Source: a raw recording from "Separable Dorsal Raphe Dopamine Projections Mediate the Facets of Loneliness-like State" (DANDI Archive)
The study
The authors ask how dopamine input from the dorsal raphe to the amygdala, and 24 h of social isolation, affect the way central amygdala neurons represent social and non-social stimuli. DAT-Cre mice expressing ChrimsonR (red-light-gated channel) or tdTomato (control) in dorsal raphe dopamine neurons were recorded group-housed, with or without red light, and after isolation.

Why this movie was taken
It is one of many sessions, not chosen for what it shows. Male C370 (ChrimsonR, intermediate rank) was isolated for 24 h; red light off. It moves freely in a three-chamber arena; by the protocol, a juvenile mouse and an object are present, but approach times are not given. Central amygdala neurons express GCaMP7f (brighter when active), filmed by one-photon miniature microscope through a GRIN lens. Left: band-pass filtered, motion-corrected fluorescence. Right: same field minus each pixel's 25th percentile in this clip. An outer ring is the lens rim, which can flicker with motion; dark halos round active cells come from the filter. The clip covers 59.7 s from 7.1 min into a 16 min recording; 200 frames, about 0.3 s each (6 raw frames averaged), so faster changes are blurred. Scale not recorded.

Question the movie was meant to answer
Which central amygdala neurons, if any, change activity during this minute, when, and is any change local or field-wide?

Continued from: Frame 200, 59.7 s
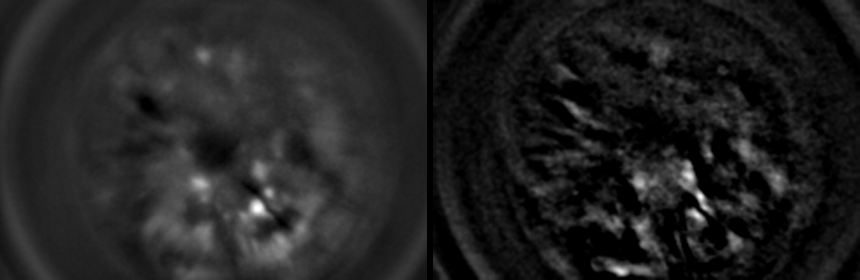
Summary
Central amygdala neurons, mostly GABAergic, integrate threat, reward and social input and inhibit one another. Their spiking admits calcium, which brightens GCaMP7f. In this isolated male, with no red light, small, changing sets of cells were active, and several returned. A vessel-side cell was raised at the start and ran down slowly. At about 6 to 7 s one far neuron, a broader source beside it and an outer vessel cell rose together. The far neuron declined to about a quarter of that rise by 16.2 s, then resumed for a second bout that peaked near 20 s and faded by about 31 s. A few scattered cells rose around 25 s, and a round cell across the vessel dominated until about 33 s. A neuron below the cluster followed at 33 s, three more sites at 34.5 to 35.1 s, and a strong responder beside the brightest resting cell from 40.5 s. The outer cell and the opening vessel-side cell returned at about 44 and 46 s, so four cells around the vessel were active together at about 49 to 53 s. The far neuron and broad source rose together again at 51 s. Tissue movement repeatedly added streaks, most strongly at 59.4 to 59.7 s.

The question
The movie answers this partly. Clearest are the far neuron's two bouts (17.7 s shows the second starting in a nearly quiet field), the neuron below the cluster (distinct at 34.2 s), the vessel-edge cell (35.7 to 39.0 s) and the strong responder at 42.6 s. The four vessel-side cells are convincing at 50.7 s, though movement distorts 50.1 s. Cellular changes are local: most onsets are staggered, a few are shared by two or three cells, and most of the field stays quiet. A smooth field-wide rise would have been removed by the band-pass filter, so it cannot be excluded. The widespread patches at 59.7 s combine streaks, dark gaps and the lens rim, so they indicate displacement. Effects of isolation, dopamine or social cues cannot be judged without matched sessions and behaviour.

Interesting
1. The far neuron had two bouts of roughly 10 and 14 s, the second starting before the first had cleared, and later gave only short events near 38 and 52 s. This could reflect lasting input, a behavioural state or intrinsic excitability. I am confident of the bouts, not the cause. Test: align them with video across the session; record spiking in slices.

2. Some cells started together more than once: the far neuron and the broad source at about 6 and 51 s, although the far neuron's second bout began without that partner. Shared input could do this, or chance. Confidence is low to moderate. By contrast, the apparent handover from far neuron to round cell is weak evidence of inhibition, because the far neuron began to fall at 20 s and the round cell rose only at about 25 s. Test: compare whole-session onset coincidences with time-shuffled traces, then silence identified cells.

3. Some responses began during tissue movement (16.8 and 40.8 s), but others began in still tissue (6, 33 s). Central amygdala cells might respond to movement or arousal, or the overlap might be chance. A link is speculative. Test: align motion-correction shifts and head acceleration with extracted traces, with a calcium-insensitive fluorophore as control.

